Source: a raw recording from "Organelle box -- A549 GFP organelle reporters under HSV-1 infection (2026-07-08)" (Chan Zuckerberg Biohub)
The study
Live A549 human lung adenocarcinoma cells, each well carrying one GFP-tagged organelle marker, were left uninfected or infected with mCherry-tagged herpes simplex virus 1 (HSV-1) at MOI 3 and imaged by spinning-disk confocal every 3 h. With this marker there are 18 uninfected fields (wells A4, D4) and 32 infected fields (B4, C4).

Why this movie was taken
It is one of the uninfected control fields, from well A4, for comparison with infected wells; it was not chosen for what it shows. Top left: GFP-PEX3 (peroxisomes), a maximum projection that may not span the cells' whole depth. Top right: label-free phase, one plane. Bottom left: the virus's mCherry channel, one plane; no virus was added here. Bottom right: Hoechst (DNA), one plane. There are 7 frames, at 0, 3, 6, 9, 12, 15 and 18 h after virus was added to the infected wells; 0.351 µm per pixel. Contrast is fixed, with gamma 0.7 on fluorescence, and the brightest parts can saturate. Bleaching, drift and focus are uncorrected. Cells can move, divide or detach unseen between frames. Fields of one well may overlap and are not independent replicates.

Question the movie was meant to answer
Without virus, what, if anything, changes over 18 h in the peroxisome marker, the cells in phase, the nuclei and the mCherry channel?

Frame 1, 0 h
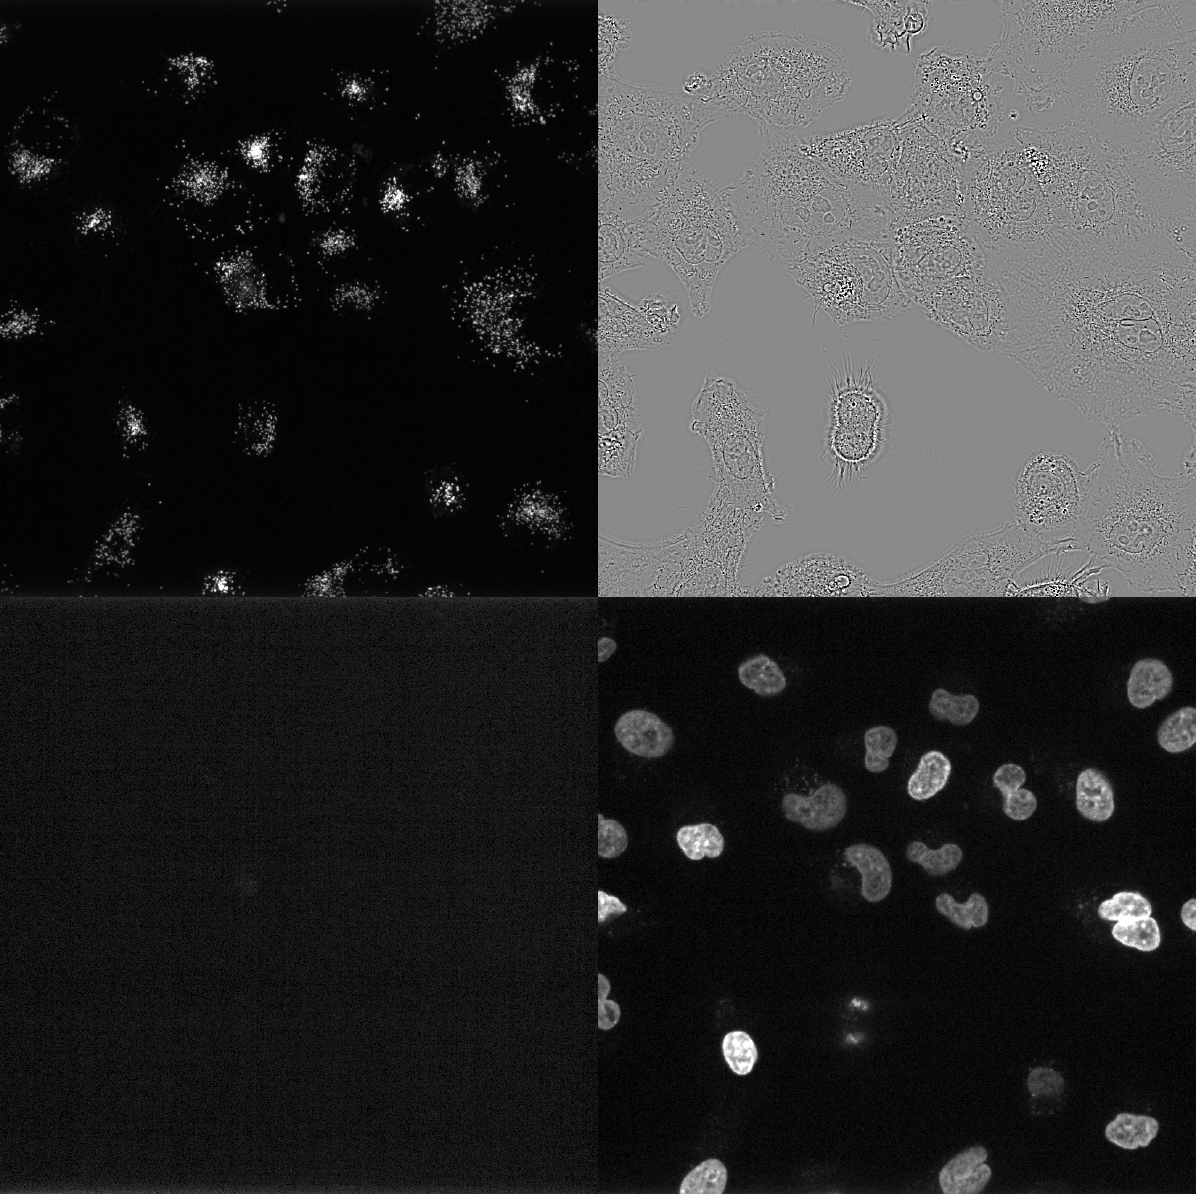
These are A549 lung carcinoma cells growing as a loose, subconfluent sheet. PEX3 sits in the peroxisome membrane and, with its partner PEX19, inserts other membrane proteins there, so GFP-PEX3 marks the organelles that oxidise very-long-chain fatty acids, handle peroxide and help make ether lipids. Peroxisomes also carry some of the antiviral adaptor MAVS, and in other work herpesviruses, including HSV-1, increase their number. This uninfected field tests how much peroxisomes and cells vary without virus.

The population is attached and proliferating. Peroxisomes are discrete puncta, crowded beside the nucleus in compact cells and dispersed in the large, spread cell, which seems to hold two abutting nuclei. One rounded cell is in late anaphase or telophase: its chromatin has separated into two compact masses, its waist is pinched, and retraction fibres still tether it to the substrate. Its peroxisomes are scattered through both halves, which would let each daughter inherit some.

Interphase nuclei range from oval to kidney-shaped or lobed, and Hoechst brightness varies, probably through DNA content, dye uptake and focal plane. The mCherry channel is essentially empty; one faint patch coincides with haze in the GFP and Hoechst channels, so it is more likely autofluorescence than viral protein.

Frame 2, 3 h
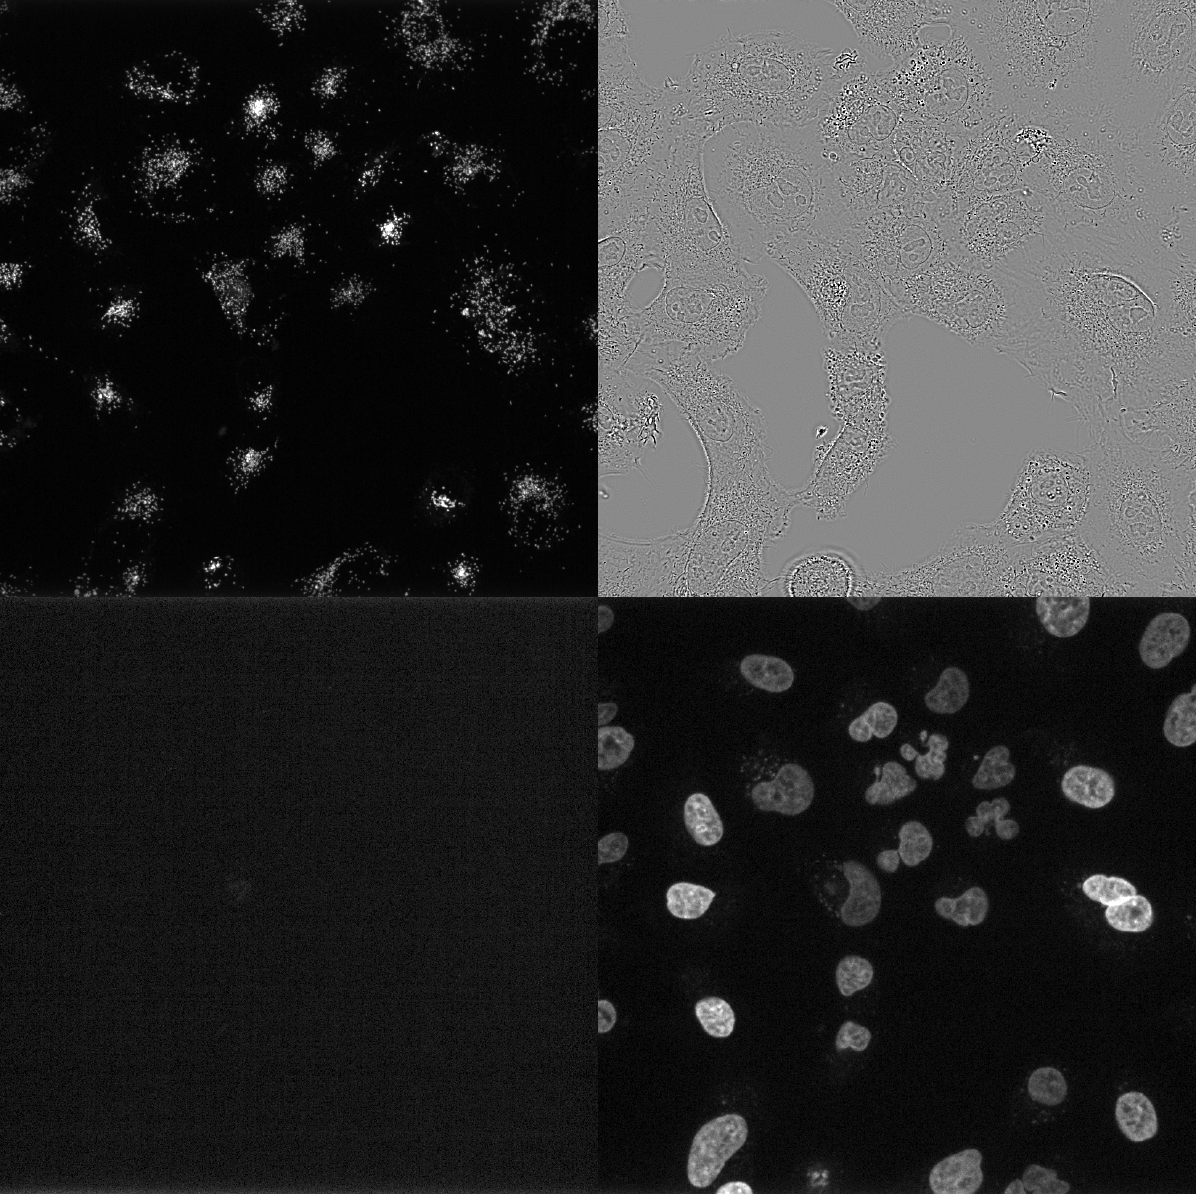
The dividing cell has completed division. Its two daughters have respread, their chromatin has decondensed into interphase nuclei, and each holds a cluster of PEX3 puncta, so both inherited peroxisomes. They remain neighbours and now link the cell island to the cells below.

Cells have also migrated and spread, closing some gaps. The central cluster has about two more nuclei, which fits two divisions between frames. A bright oval nucleus is replaced by two dimmer, irregular ones that together carry most of its Hoechst signal. Beside it, a single cell with a two-lobed nucleus has become two cells with a boundary between them, one with a compact PEX3 cluster and the other with sparse puncta; if they are sisters, they inherited peroxisomes unequally. Several nuclei in the cluster are strongly lobed, some with small satellite bodies, perhaps micronuclei from missegregation; such shapes therefore arise without virus. At the lower edge one cell has rounded, with faint, patchy Hoechst; entry into mitosis and detachment are both possible.

Peroxisomes remain punctate, although one compact cell now packs them into a tighter cluster. The only faint mCherry patch moved with its cell and matches a granular inclusion that the kidney-shaped nucleus curves around, supporting autofluorescence, probably from a lysosome or engulfed debris.

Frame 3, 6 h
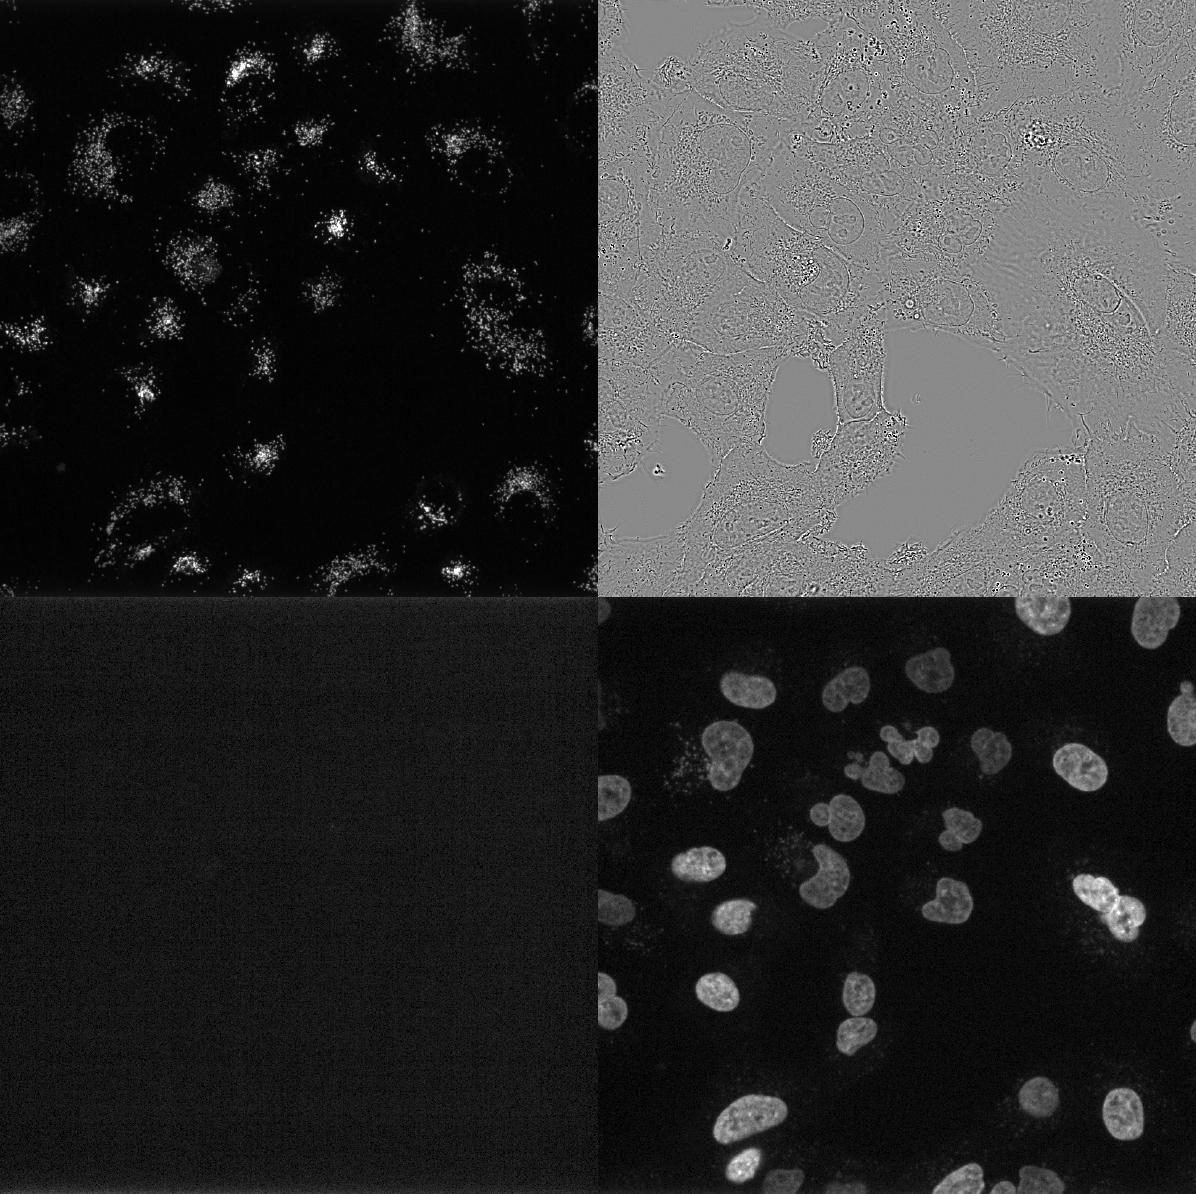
The sheet keeps closing through migration, and another division has probably finished. Cells on the left have advanced toward the central island and sealed most of the long cleft, leaving a small enclosed gap beside the daughter pair, whose nuclei now nearly abut. Their PEX3 clusters lie on the outer sides, facing away from each other. Where the rounded cell sat at the lower edge, two dim nuclei with separate PEX3 clusters now flank its position in flat cytoplasm, so mitosis is now likelier than detachment.

Peroxisomes remain punctate but reposition as cells change shape. Several cells now carry crescents around or beside the nucleus, including the large cell at upper left, probably reflecting microtubule-based organisation and available cytoplasm. Multilobed nuclei persist and deform as their cells move, without visible collapse.

The mCherry patch has faded almost to background, as autofluorescence could through bleaching or leaving the focal plane; no viral-like signal replaces it.

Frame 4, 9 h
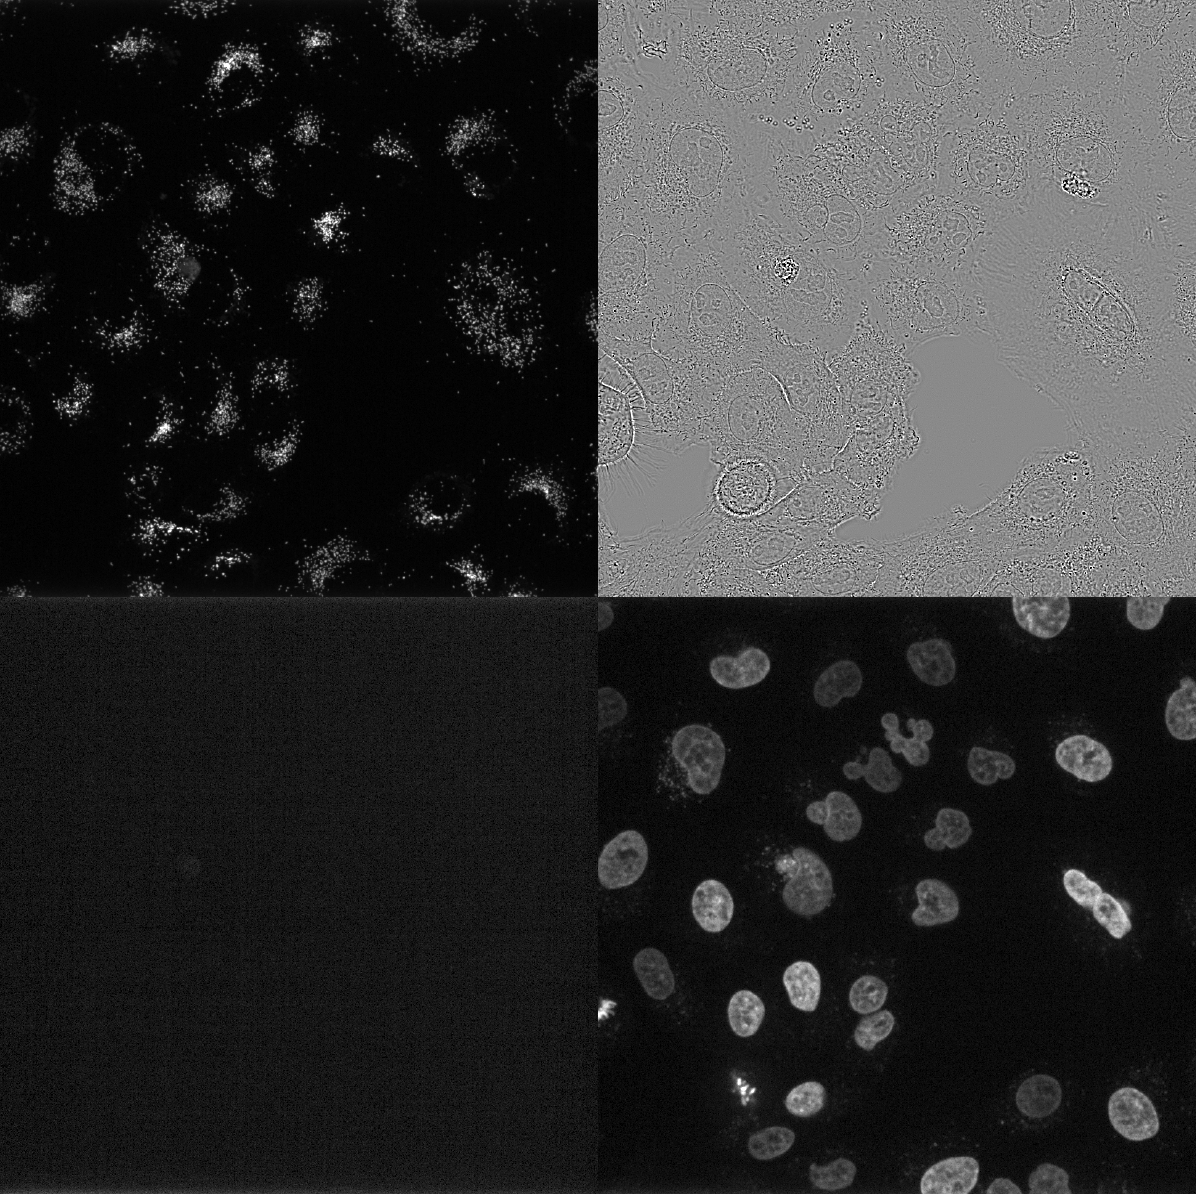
The sheet keeps closing as cells crawl into free space while others divide. Neighbours moving in from the left have filled the small enclosed gap beside the daughter pair; tracked displacement can account for the extra nucleus there without a division.

Two more cells are probably in mitosis. Each has rounded up and contains bright, condensed chromatin, and the one at the left edge keeps retraction fibres. The lower one, probably the cell with the large elongated nucleus at 6 h, has irregular chromatin clumps that suggest prometaphase; apoptosis is less likely without blebs. Dispersed PEX3 puncta remain in both regions. Elsewhere peroxisomes stay punctate, and they spread more evenly around the abutting nuclei of the large, probably binucleate cell.

The faint mCherry patch returns beside the indented nucleus. The matching haze in the GFP projection never faded, so the single-plane dimming at 6 h was probably a focus effect rather than bleaching. The inclusion's granules have now become bright with Hoechst, suggesting engulfed debris or dye-loaded lysosomes, or simply that they have entered the focal plane. No other mCherry signal appears.

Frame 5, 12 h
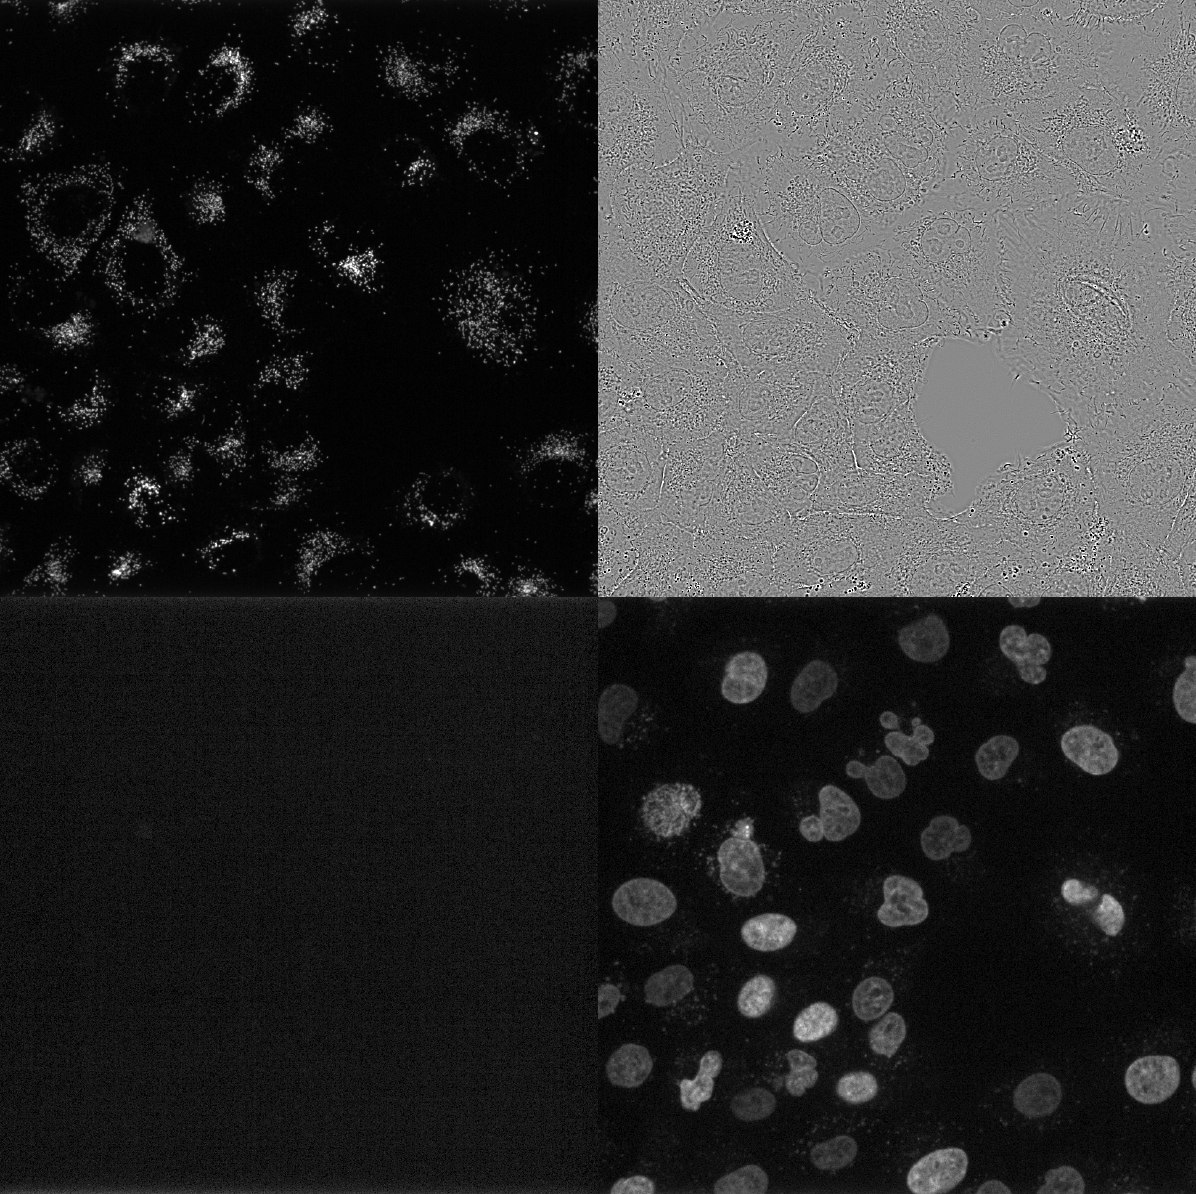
The two cells that rounded up at 9 h have returned to flat cytoplasm, and the population keeps filling its space. Two lobed nuclei, unequal in Hoechst brightness and each beside PEX3 puncta, lie near where the lower cell's clumped chromatin was. They are probably its daughters, and imperfect segregation could explain their shape, but crowding prevents certain tracking. At the left edge, new interphase nuclei fit a completed division. Advancing cells have closed the lower-left gap and narrowed the central one.

Another cell, at the upper left, appears to be entering mitosis: its chromatin has become granular and threadlike, as in prophase, while it is still spread. Its peroxisomes, previously clustered on one side, now ring the nucleus, perhaps as interphase microtubules reorganise. The neighbour with the inclusion also redistributes its puncta without condensing chromatin, so this change is not specific to mitosis.

The nuclei of the large, probably binucleate cell have not condensed. A gap now shows between them, but their centres are still about 14 µm apart, as at 9 h, and each has a smaller outline in this plane; a changed focal section or nuclear tilt explains this better than separation. Peroxisomes fill the region around them. The faint mCherry patch again follows the inclusion; no viral-like signal appears.

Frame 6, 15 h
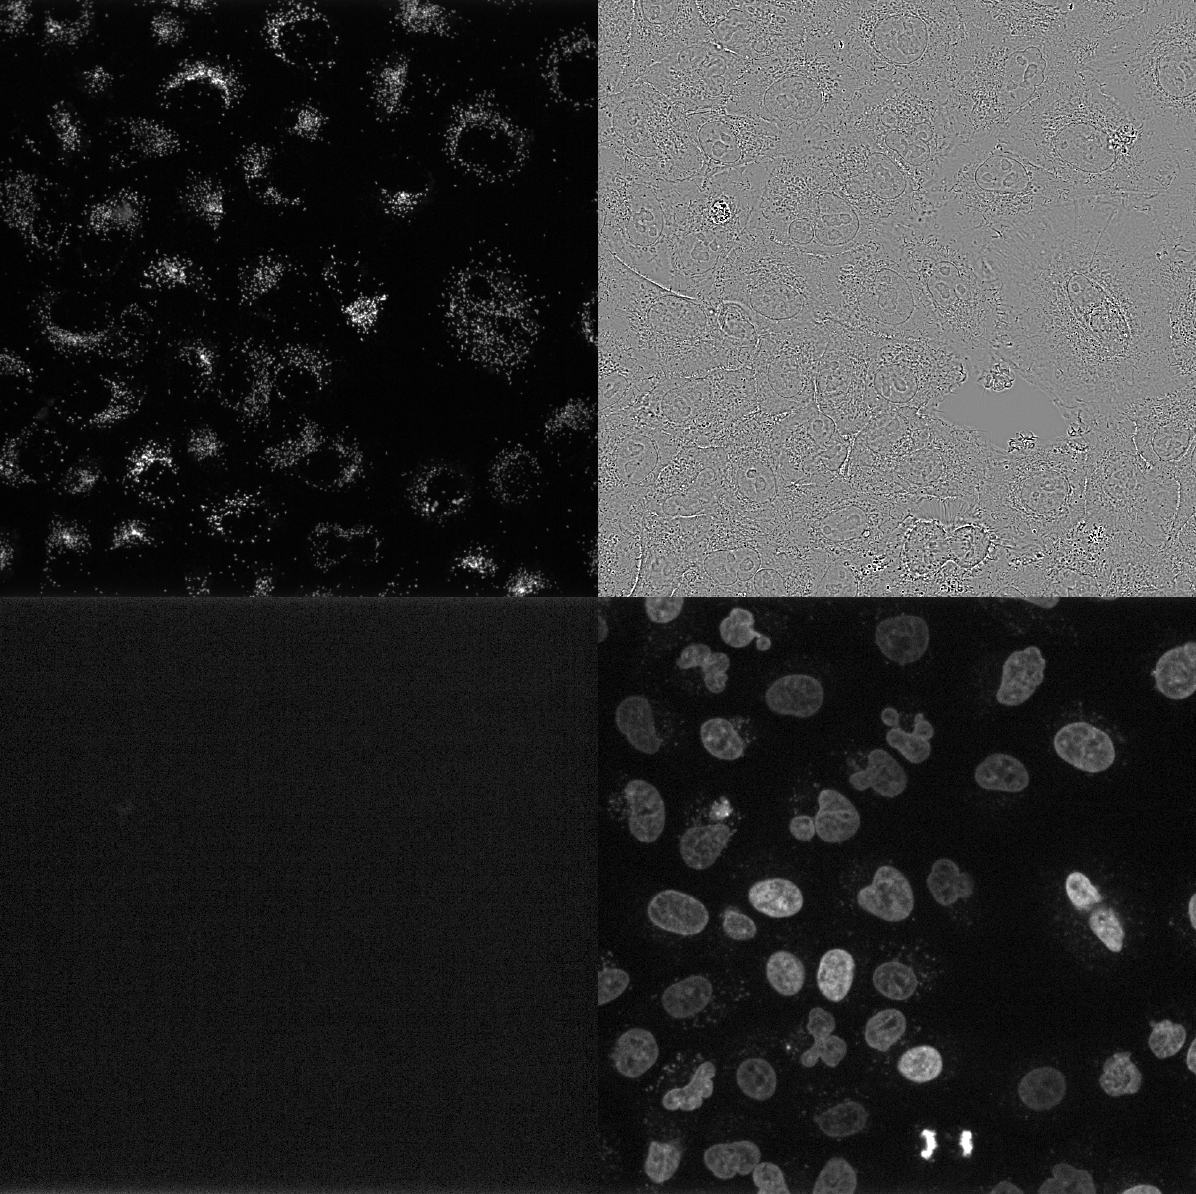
Cells are still dividing as migration shrinks the last large gap. At the lower edge, one cell is in late anaphase: its chromatin has separated into two intensely condensed masses about 13 µm apart, and its waist is narrowing as cytokinesis begins. The large oval nucleus there at 12 h is its likely parent. That nucleus's dense PEX3 crescent has given way to sparse puncta in both halves, probably as mitosis dismantles the interphase microtubule array, favouring inheritance by both daughters.

To the right, two smaller nuclei with separate PEX3 clusters replace one large nucleus, each with about half its Hoechst signal, fitting a completed division. At the upper left, the nucleus with threadlike chromatin has given way to two interphase nuclei, each with about half its Hoechst signal and its own PEX3 puncta, so that cell has probably divided. Just above, an indented nucleus is replaced by two lobed ones, one with a satellite body, suggesting another division, perhaps with missegregation.

In the probably binucleate cell both nuclei show larger sections again, their centres now about 16 µm apart, still without condensing. In an interphase cell at upper right, peroxisomes now ring the nucleus; this redistribution needs neither virus nor mitosis. The Hoechst-bright inclusion has moved clear of its nucleus, and the faint mCherry patch follows it, with no viral-like signal elsewhere.

